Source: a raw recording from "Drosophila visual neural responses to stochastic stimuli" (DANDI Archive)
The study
The authors use two-photon microscopy to image neurons of the motion-detection circuit in the optic lobe of living fruit flies viewing visual stimuli. They alter ion channel expression in single cell types to ask how input timing affects speed tuning. T4 (light edges) and T5 (dark edges) are direction-selective cells.

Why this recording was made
It is one of many. By its label (T4T5_GC6f_SloRNAi) this female is a genetic control: it carries the slo RNAi transgene with no target cell type. T4 and T5 express GCaMP6f, which brightens as calcium rises. Left: fluorescence, fixed contrast. Right: change from each pixel's 25th percentile in this clip (dF/F, black -44.0%, white +487.4%, dim pixels damped). The clip covers the first 780 of 12762 raw frames, 4 averaged per frame (about 0.31 s), 0 to 59.69 s at the stated 13 Hz; a conflicting 3 Hz header is taken to be an error. Averaging and smoothing limit fast or fine detail. What was shown during the clip is not stored; scale is not recorded. Frames appear already motion-corrected, so black margins and jumps can occur; bleaching is uncorrected. Stripes or uniform flicker are probably stray stimulus light. The view may be rotated or mirrored. The clip was not chosen for its content.

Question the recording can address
Does the calcium signal in the imaged T4 and T5 neurons change during this minute, and if so where, when and for how long?

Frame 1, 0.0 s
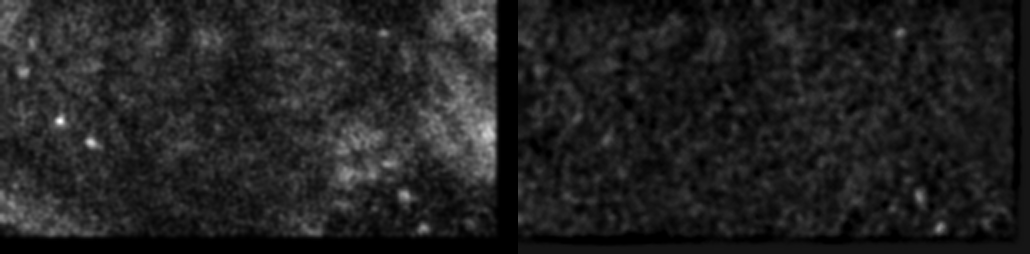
T4 and T5 neurons are the fly's first strongly direction-selective cells in the motion pathway. From other work, T4 dendrites in the medulla collect inputs about light edges and T5 dendrites in the lobula collect inputs about dark edges. Both compare signals from neighbouring points in space that arrive with different delays, and both send axons into four lobula plate layers, one per motion direction. Depolarisation opens voltage-gated calcium channels, so GCaMP6f brightens when a cell's preferred motion crosses its small field of view. slo encodes a calcium-activated potassium channel that helps repolarise neurons; knocking it down in an input cell could change that cell's timing, and so T4 and T5 speed tuning. This control fly carries the RNAi without a target cell type, so its channels should be intact.

At the start, the population looks mostly quiet. The dim, grainy neuropil and the brighter patches of labelled processes, probably denser arbors or more indicator, sit close to their own baselines, so brightness here does not mean activity. A few small spots beside one bright patch and one farther off are modestly above baseline, perhaps single terminals with raised calcium, though noise or slight movement could do the same. The neuropil layer cannot be identified from this view.

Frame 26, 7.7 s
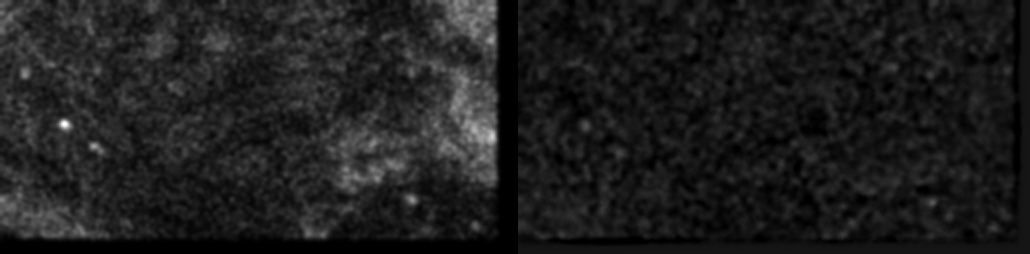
One small group of processes at the lower margin of the densely labelled patch probably had a brief calcium rise in the first two seconds, while most of the T4/T5 population stayed near baseline. GCaMP6f is already raised there at 0.3 s, is highest at about 0.6–0.9 s as a compact spot with a fainter extension, and is back to baseline by about 2.2 s. A second, weaker group at the margin opposite the lower edge rises and falls with it. That is short enough for a brief bout of calcium entry followed by clearance and indicator unbinding, perhaps in one or a few neighbouring terminals at each site. The clip may have opened at the tail of a response, since the background also dims evenly over these seconds, probably stray stimulus light. A focus shift is not excluded, but would have to brighten two distant sites together.

From then to 7.7 s no region shows a sustained or coordinated rise. The two bright puncta far from this patch wax and wane only slightly, more like movement or noise than firing. Such sparse activity would fit cells receiving little preferred motion, but the stimulus is unknown.

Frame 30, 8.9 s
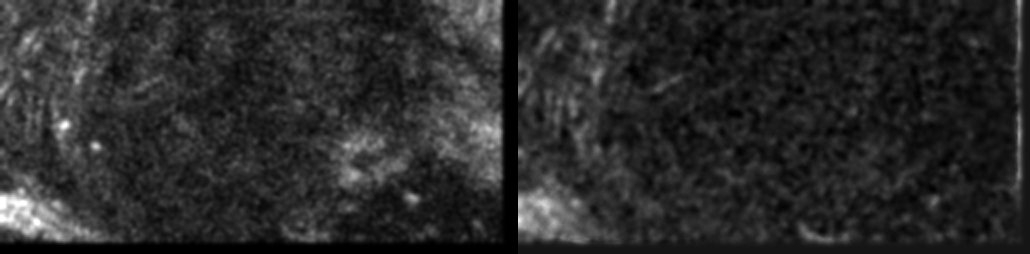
A sustained signal rise begins in one part of the T4/T5 population, probably calcium entry shared by many neighbouring processes, although labelled tissue moving into focus could add to it. The dense patch at the lower corner, on the side of the two bright puncta, starts rising at 8.0 s, is strongly raised in dF/F by 8.3 s and stays high to 8.9 s. Fine, roughly parallel processes above it emerge from 8.3 s, while the dense patches on the opposite side hardly change. Such a local, lasting rise would suit cells sharing a preferred direction or part of the visual field and driven repeatedly, with GCaMP6f decaying too slowly to return to baseline between bouts.

Movement remains an alternative: one punctum fades at 8.6 s and returns, the corrected field shifts, and a curved process appears at the lower edge at 8.9 s. However, the background starts to lift evenly by 8.6 s, probably stray stimulus light, and in another control fly recorded the same way local activity also begins near 8.3 s. A stimulus coming on is therefore the better explanation, though what it showed is unknown.

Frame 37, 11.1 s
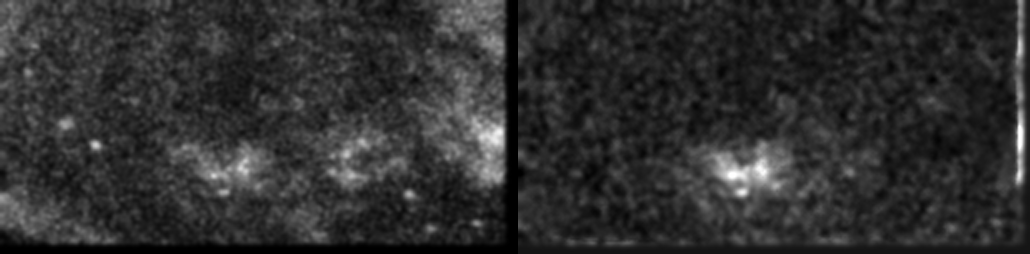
Calcium probably rises in neighbouring groups of T4/T5 processes one after another, as a moving edge could produce in a retinotopic map. By 10.5 s GCaMP6f is bright in processes along the lower margin of the ring-shaped patch. At 10.8 s the signal spreads weakly toward the two puncta, and at 11.1 s a cluster between the puncta and the patch is strongly raised while the first site has faded. Both puncta and the patch hold nearly the same positions meanwhile, so sideways movement alone is unlikely, though a tilt in focus remains possible. Separate cells driven in turn would fit better than calcium diffusing through tissue, but the stimulus is unknown.

The earlier corner rise fades from about 9.2 s, and the strands are nearly gone by 10.5 s. The outer punctum disappears again at 9.2 s and returns, but the inner punctum and distant spot do not dim with it, so a general focus shift would not explain the whole rise. The ring-shaped patch also brightens at 9.2–9.8 s, to about 60% above its baseline, along with a short oblique process farther from the lower edge. Weak drive probably reached several sites before the ordered sequence began.

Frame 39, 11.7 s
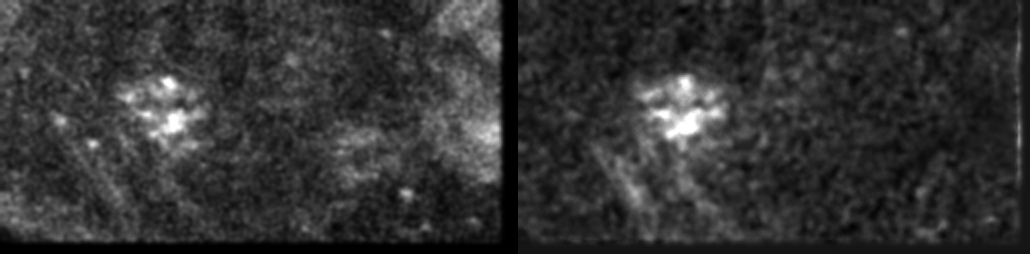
The calcium signal keeps passing from one group of T4/T5 processes to the next, strengthening the case for a moving stimulus crossing a retinotopic map. GCaMP6f is already fading in the previously active cluster at 11.4 s, while processes nearer the two puncta brighten strongly. By 11.7 s a broader, lobed cluster of processes is raised there, and the former site is almost back to baseline. The puncta and ring-shaped patch barely move, so one structure sliding through the field is unlikely.

Oblique strands running from near the active cluster toward the lower edge brighten too. The strand seen at 11.4 s weakens, and parallel ones closer to the puncta stand out at 11.7 s, shifting the same way as the cluster. They are probably neurites of successively driven cells filling with calcium, although continuity with the cluster is not resolved and a focus tilt could still contribute. The similar strands at 8.3 s may therefore also have been activity.

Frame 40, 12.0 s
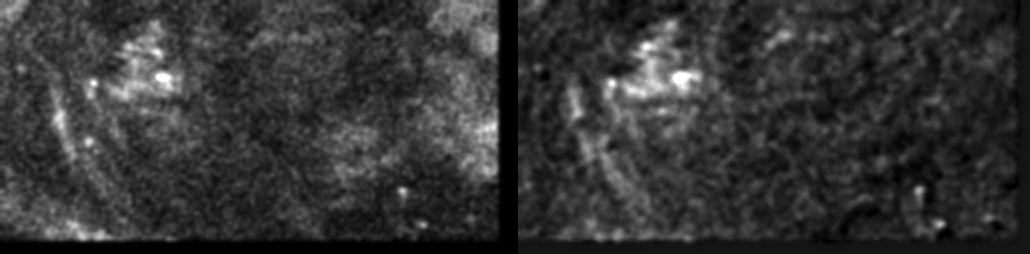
The wave of calcium moves on to a further group of T4/T5 processes. Most of the cluster that was strongly raised at 11.7 s has fallen back toward baseline, and GCaMP6f is now high in processes beside it, mainly farther from the lower edge and slightly toward the puncta's side. This group holds one intense spot and several weaker branches, with a different arrangement from the previous lobes, so it is probably a new set of terminals or arbors rather than the same ones displaced. The path now bends, as might happen if the map curves through this plane.

The strands also hand over: the outermost one, a curved process passing through the outer punctum, brightens along its length, which would suit a neurite of a newly driven cell. The field shifts slightly, giving paired bright and dark edges at a distant spot, but the ring-shaped patch stays nearly in place. That shift is too small to explain the cluster's change, though a focus tilt could still contribute to the strand and to the mild brightening at the lower edge.

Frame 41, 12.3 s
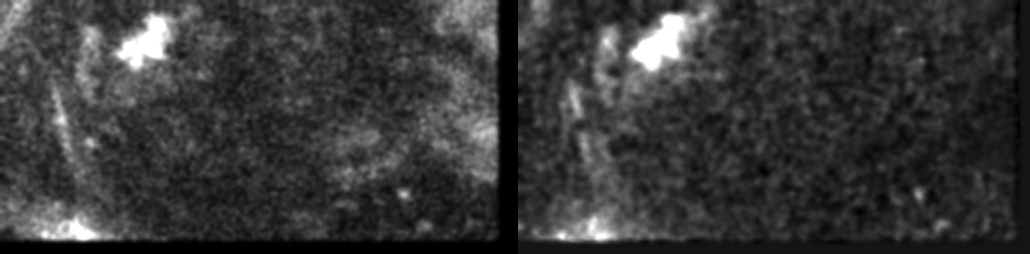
The T4/T5 response reaches its strongest point so far, in a compact, lobed group of processes farther from the lower edge. Its upper branches were already moderately raised at 12.0 s. By 12.3 s they and their neighbours reach the top of the display in both fluorescence and dF/F, so their internal structure is lost. This suggests strong calcium entry into several closely packed terminals or arbors, although a low baseline would exaggerate dF/F.

The intense spot of 12.0 s has meanwhile fallen almost to baseline. That is fast but plausible for GCaMP6f, and continues the sequential recruitment. A fainter, elongated process nearer the puncta is also raised. The outer strand stays bright while the oblique strands beside it fade.

The patch at the lower edge brightens again, a second co-occurrence with the strands after 8.3 s, perhaps reflecting shared drive. The ring-shaped patch and distant spot hold their places, which argues against large sideways motion, but local focus change remains possible.

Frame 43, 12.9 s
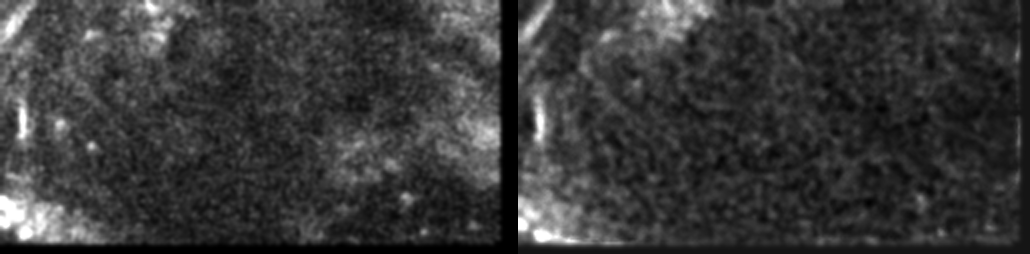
The strongly driven T4/T5 group shuts down while recruitment continues outward, past the puncta. The saturated cluster shrinks at 12.6 s, with its brightest part farther from the lower edge, and by 12.9 s only a diffuse remnant is left. That drop within about 0.6 s suggests calcium entry was brief, with clearance and GCaMP6f unbinding now dominating. The elongated process nearer the puncta flares at one spot at 12.6 s, then also fades.

The strand through the outer punctum is gone by 12.6 s, but the punctum remains, so the two probably only overlap rather than being one neurite. Faint processes farther out appear at 12.6 s, and one short segment is bright by 12.9 s, while an oblique process in the far corner rises. The lower-edge activity shifts outward too, which suits different parts of a retinotopic array sharing one moving drive. The puncta and distant spot stay put, so sideways motion is unlikely, though a focus tilt could still contribute.

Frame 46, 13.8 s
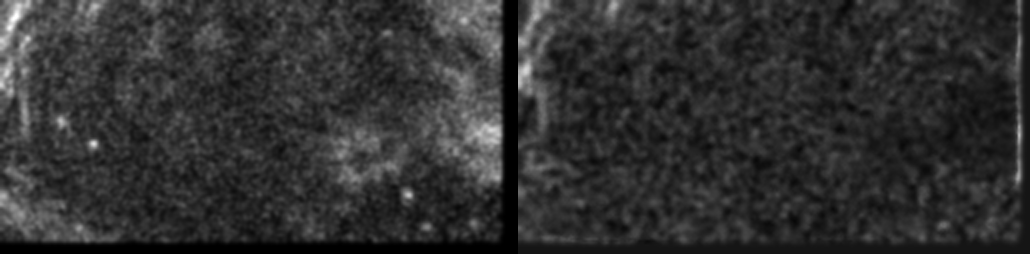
The response is winding down across most of the imaged T4/T5 population, with the last activity confined to its outer margin, beyond the puncta. The dense lower-corner patch, at its peak at 12.9 s, loses about a third of its dF/F by 13.2 s and most of it by 13.5 s, and is little raised by 13.8 s, as is the remnant of the saturated group. The bright segment fades gradually over the same 0.9 s. These declines probably reflect drive ending, with clearance and GCaMP6f unbinding then lowering the signal. The corner falls fast but not instantly, so a change of focus is not needed to explain it.

Recruitment has not fully stopped. Two fine oblique strands beyond the former cluster rise at 13.2–13.5 s, then weaken, while processes just outside the fading segment brighten by 13.5–13.8 s. This continues the outward handover, probably as the drive leaves the field. The puncta and ring-shaped patch hold their places, so sideways motion cannot explain it. The thin line at the opposite margin is probably a registration edge, not a neurite.

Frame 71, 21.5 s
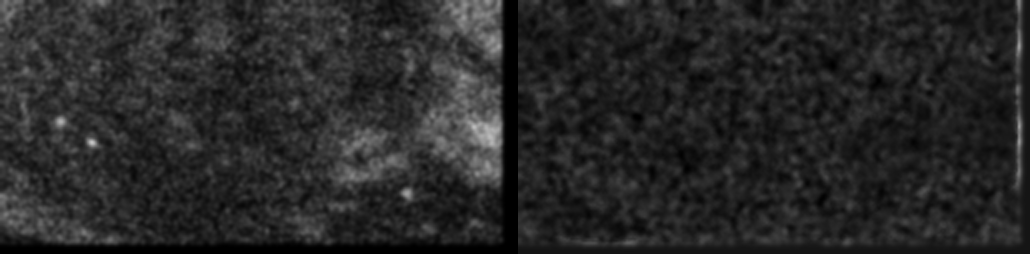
The T4/T5 population returns to rest, ending an episode of roughly 7 s that began at 8.0 s. The last raised processes, at the outer margin beyond the puncta, are reduced to a weak oblique segment and a fainter upright strand in dF/F at 15.1 s, and both are at baseline by 16.3 s. Drive to these cells has probably stopped, letting calcium clear and GCaMP6f unbind. No group is then clearly recruited up to 21.5 s, which fits absent or ineffective motion and little ongoing activity, though the stimulus is unknown.

The quiet period also helps judge movement. The field shifts at 15.1–16.3 s and the inner punctum dims, then recovers by 17.8 s, yet no cluster or fan of strands appears. That strengthens the case that the earlier sequence was mostly calcium, although a different focus tilt is not excluded. A faint upright process persists near the outer margin at 21.5 s, so at least one strand there probably brightened in place. Weak spots near the distant spot at 20.3 s are probably residual movement.

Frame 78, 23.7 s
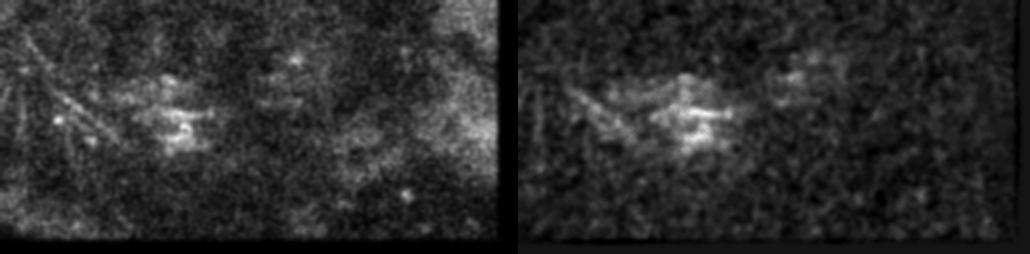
A second wave of calcium crosses the T4/T5 population along much the same path as the first, which makes a repeated moving stimulus more likely than a chance focus change. The cells stay at rest to 22.2 s, then GCaMP6f rises weakly below the ring-shaped patch, faintly at 22.5 s and clearly at 22.8 s. The activity passes to processes nearer the puncta at 23.1 s and strengthens there at 23.4 s. By 23.7 s the side nearer the patch has faded, leaving a bright elongated process and a lobed one beside it, probably terminals or arbors of newly driven cells.

A weaker group farther from the lower edge rises with them, so drive now reaches at least two separate sites. Oblique strands near the puncta brighten, as in the first wave, but the lower-corner patch barely changes. Corner and strands therefore need not be driven together, and the ordered wave does not require a corner rise before it. The puncta nearly hold position; a focus tilt could still affect the strands.

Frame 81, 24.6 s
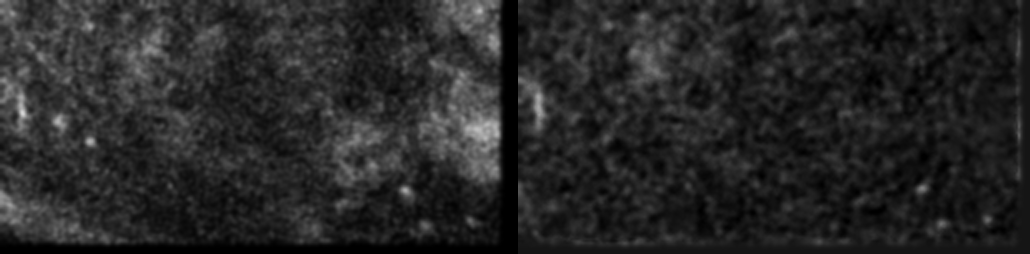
The second calcium wave nears the end of its crossing of the T4/T5 population, with drive passing away from the lower edge and out beyond the puncta, as it did in the first. The elongated and lobed processes fade by 24.0 s, while neighbouring processes farther from the lower edge and nearer the puncta's side are raised. A compact, rounder group farther along takes over at 24.3 s, and by 24.6 s the signal there is diffuse and lies still farther along. The weaker separate group is nearly gone by 24.0 s.

The strands hand over too. A straight oblique neurite in the far corner flares at 24.0 s and weakens by 24.3 s, when a short upright segment beyond the outer punctum brightens, holding to 24.6 s. A similar segment ended the first wave, so these cells are probably driven late each time. This run is weaker but travels at about the same pace, so its weakness could reflect lower effective contrast or a different set of cells rather than a faster stimulus. The background falls evenly from 24.0 s, probably stray stimulus light dimming, as a dark edge filling the screen could do. The puncta nearly hold position, although brief distant-spot changes suggest slight movement, and a focus tilt could sharpen the thin strands.

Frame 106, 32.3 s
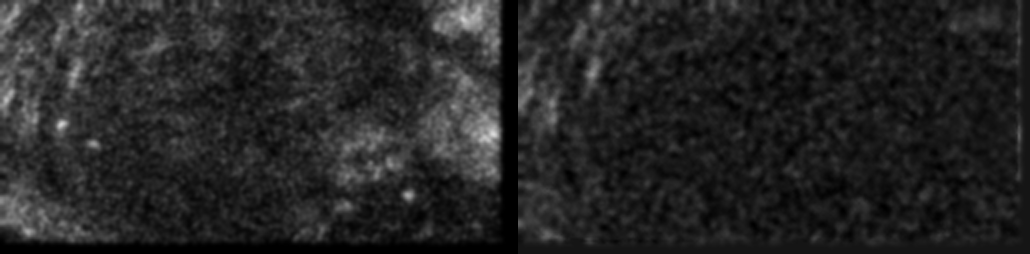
The second wave takes a last step before the T4/T5 population rests, then a set of fine processes beyond the puncta becomes active. At 24.9–25.5 s GCaMP6f is weakly raised in a group at the margin opposite the lower edge, the next site along the path, while the upright segment fades. All are at baseline by 25.8 s, so drive to the late cells has probably stopped and their calcium has cleared. No group then rises clearly until 31.7 s; the faint oblique neurite at 28.3 s barely exceeds noise in dF/F.

From 32.0 s a spot at the outer margin rises, and at 32.3 s several roughly parallel strands are raised together, with a weak rise in the lower-corner patch and no active cluster near the ring-shaped patch. This resembles the start of the 8.0 s episode, so the strand-and-corner pattern recurs. The background begins to lift evenly at the same time, probably stray stimulus light, so shared calcium entry at the start of a stimulus is the better explanation. The inner punctum dims and the registration edge changes, so a small focus shift may still add to the strands.

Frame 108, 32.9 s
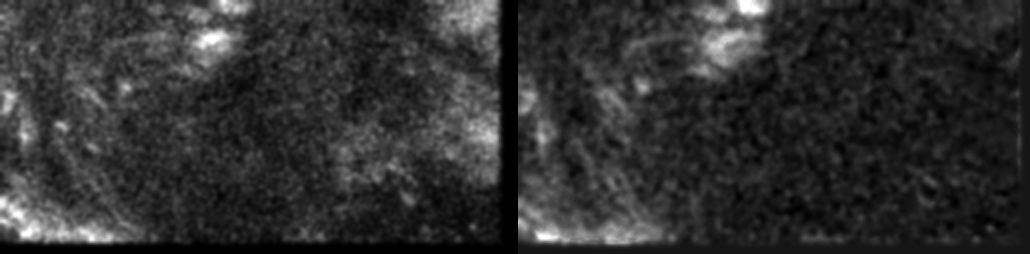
A third, stronger calcium episode recruits several parts of the T4/T5 population within about 0.6 s. By 32.6 s GCaMP6f saturates in the lower-corner patch, and one upright and one oblique neurite brighten near the puncta, while a cluster appears at the margin opposite the lower edge. By 32.9 s activity in that cluster extends toward the lower edge, the corner signal spreads inward along that edge, and the first strands weaken as neighbours farther from the outer margin rise.

This progression runs roughly opposite to the two earlier waves, as it might if the stimulus reversed and drove cells preferring the other direction, though the stimulus and lobula plate layers are unknown. The puncta nearly hold position, so sideways movement cannot explain the handover. The distant spot smears, however, and a focus tilt could still affect the fine strands.

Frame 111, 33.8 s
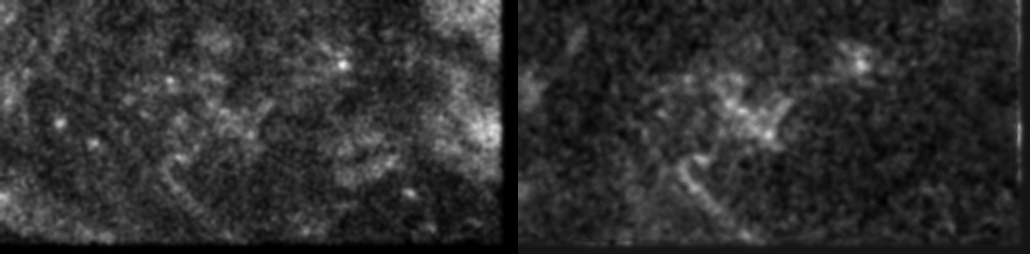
The third calcium wave peaks and hands over inward, toward the ring-shaped patch and the lower edge, strengthening the case that it runs opposite to the first two. GCaMP6f saturates in the cluster at 33.2 s, where several neighbouring terminals or arbors are probably strongly driven. By 33.5 s that site has partly faded to branched processes, with a bright spot on its lower-edge side. By 33.8 s the cluster is almost at baseline, and weaker, diffuse branches nearer the lower edge have taken over, with a small separate group raised farther toward the ring-shaped patch's side.

One oblique neurite inward of the puncta brightens at 33.2–33.5 s, and by 33.8 s the signal lies on a strand slightly farther inward. The corner signal shifts inward too, then falls to near baseline by 33.5 s. The puncta hold position, so sideways movement cannot explain this order, although a focus tilt could still affect the strands. A reversed stimulus would fit, but is not recorded.

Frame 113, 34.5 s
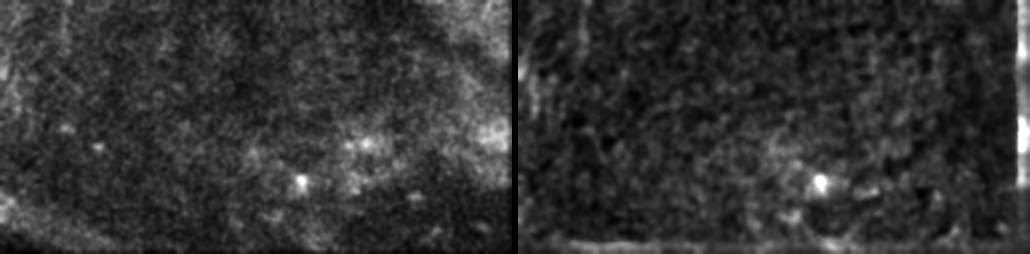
The third calcium wave is completing its crossing of the T4/T5 population, with drive passing to processes beside the ring-shaped patch, near where the first two waves began. This supports a reversed order of recruitment. By 34.2 s the diffuse branches have mostly faded and GCaMP6f saturates in a compact, branched group nearer the lower edge. By 34.5 s that group is almost at baseline, and one small intense spot farther along is saturated, perhaps a single terminal or a few packed ones, with weaker spots toward the lower edge.

The bright oblique neurite is largely gone by 34.2 s, when two short parallel pieces remain, and these too fade by 34.5 s. The small separate group also decays. Processes at the outer margin flare at 34.2 s and then weaken, so not all activity follows the inward path.

The field shifts slightly at 34.5 s, far less than the active site moves, so translation cannot explain the handover. The ring-shaped patch itself begins to brighten, its average dF/F rising from about 20% to 60%. Calcium entry reaching the patch would fit the path, although the shift could account for part of the rise.

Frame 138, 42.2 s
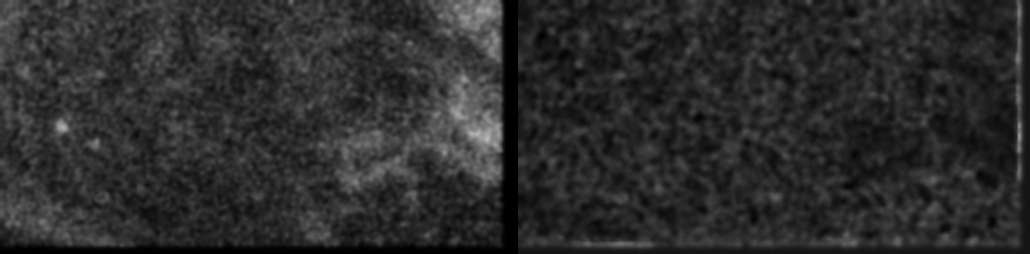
The third wave ends in the ring-shaped patch, and the T4/T5 population then returns to rest. At 34.8 s GCaMP6f is raised in several spots around the ring and below it, and the intense spot of 34.5 s has faded. The ring itself still stands out at 35.1 s and is close to baseline by 35.7 s. Drive has probably moved on to terminals in the patch, the site where the first two waves began, and then stopped, with calcium clearance and GCaMP6f unbinding following. The field has nearly settled by 35.1 s while the ring is still raised, so the shift seen a moment before is not the whole cause.

Processes at the outer margin recover more slowly. A spot there rises again at 36.3–36.6 s and fades over the next 3 s, so a few cells are probably still driven after the wave. No new group joins in sequence up to 42.2 s, which would fit a pause in effective motion, although the stimulus is unknown.

This rest is another test of movement. The two puncta trade brightness, the inner one stronger at 36.9–38.2 s and the outer one from 39.7 s, while the corrected field edge drifts. Yet no cluster or strand sequence appears, strengthening the case that the waves were mostly calcium.

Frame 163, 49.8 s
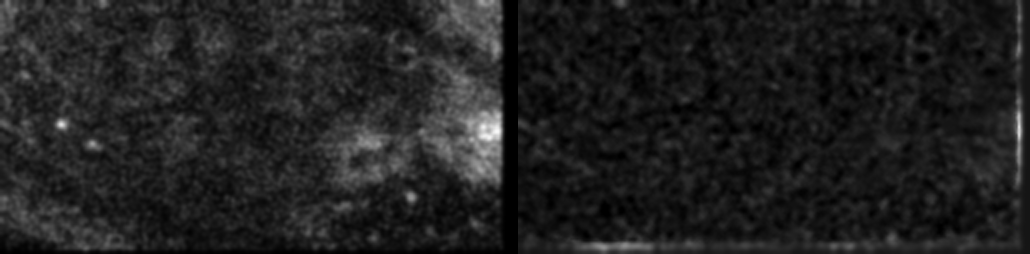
A fourth calcium wave crosses the T4/T5 population, in the same order as the third and opposite to the first two. The cells stay near baseline to 44.3 s. GCaMP6f then rises at the margin opposite the lower edge from 44.6 s and is strongest there at 45.2 s. By 45.5 s the active group lies slightly nearer the lower edge, and an oblique neurite inward of the puncta flares. By 45.8 s this group is fading into diffuse branches, and a separate group appears farther toward the ring-shaped patch's side. At 46.2 s that group is a bright cluster of spots, probably neighbouring terminals or arbors, and a finely streaked band is raised between puncta and patch. At 46.5 s the band's activity lies nearer the patch, and from 46.8 s weak rises reach processes in and below it. The crossing takes about 1.8 s, close to the earlier waves, as a moving edge crossing the retinotopic map in the reverse direction could produce.

The puncta fade at 46.2 s and return by 47.4 s, and the field shifts slightly, so focus may contribute to the streaked band. It would not explain the ordered handover. A short oblique pair in the far corner is raised at 46.8–47.7 s, and weak spots below the patch last to about 48.6 s. Little remains by 49.8 s. The background falls evenly after 46.8 s, probably stray stimulus light dimming.

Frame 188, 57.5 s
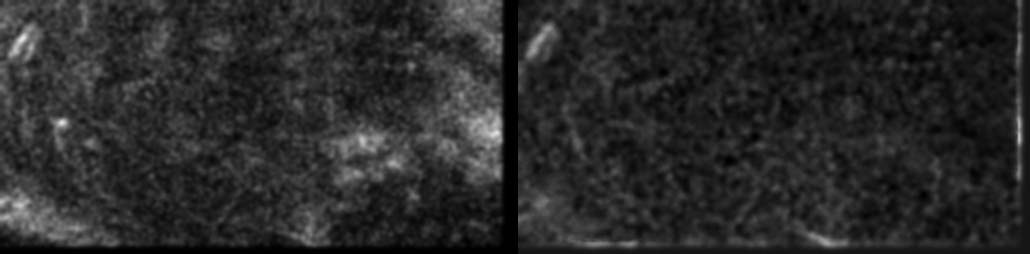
The T4/T5 population rests for about 5 s, then a fifth episode begins in the lower-corner patch and the strands near the puncta, much as the first did. No group rises above noise in dF/F from 51.1 to 55.1 s, even when the field shifts slightly at 52.3 s, so translation alone does not create these signals. The corner patch starts to rise at 56.3 s and reaches about twice its baseline by 56.9–57.2 s. Upright strands near and through the outer punctum stand out at 56.9 s, then weaken by 57.5 s.

By then GCaMP6f is clearly raised in a short oblique pair of parallel processes in the far corner, much like the pair at 47.4 s. A thin strand beside the outer punctum stays raised, and so does a curved process at the lower edge, below the ring-shaped patch, similar to the one at 8.9 s. Calcium is probably entering cells at several sites under shared drive. The background lifts evenly from about 56 s, probably stray stimulus light, and does so at the same time in two other control flies, so a stimulus onset is more likely than a chance focus shift. The inner punctum dims at 57.5 s, so focus may still add to the thin strands. No cluster is yet recruited in sequence, so this is not yet a travelling wave.

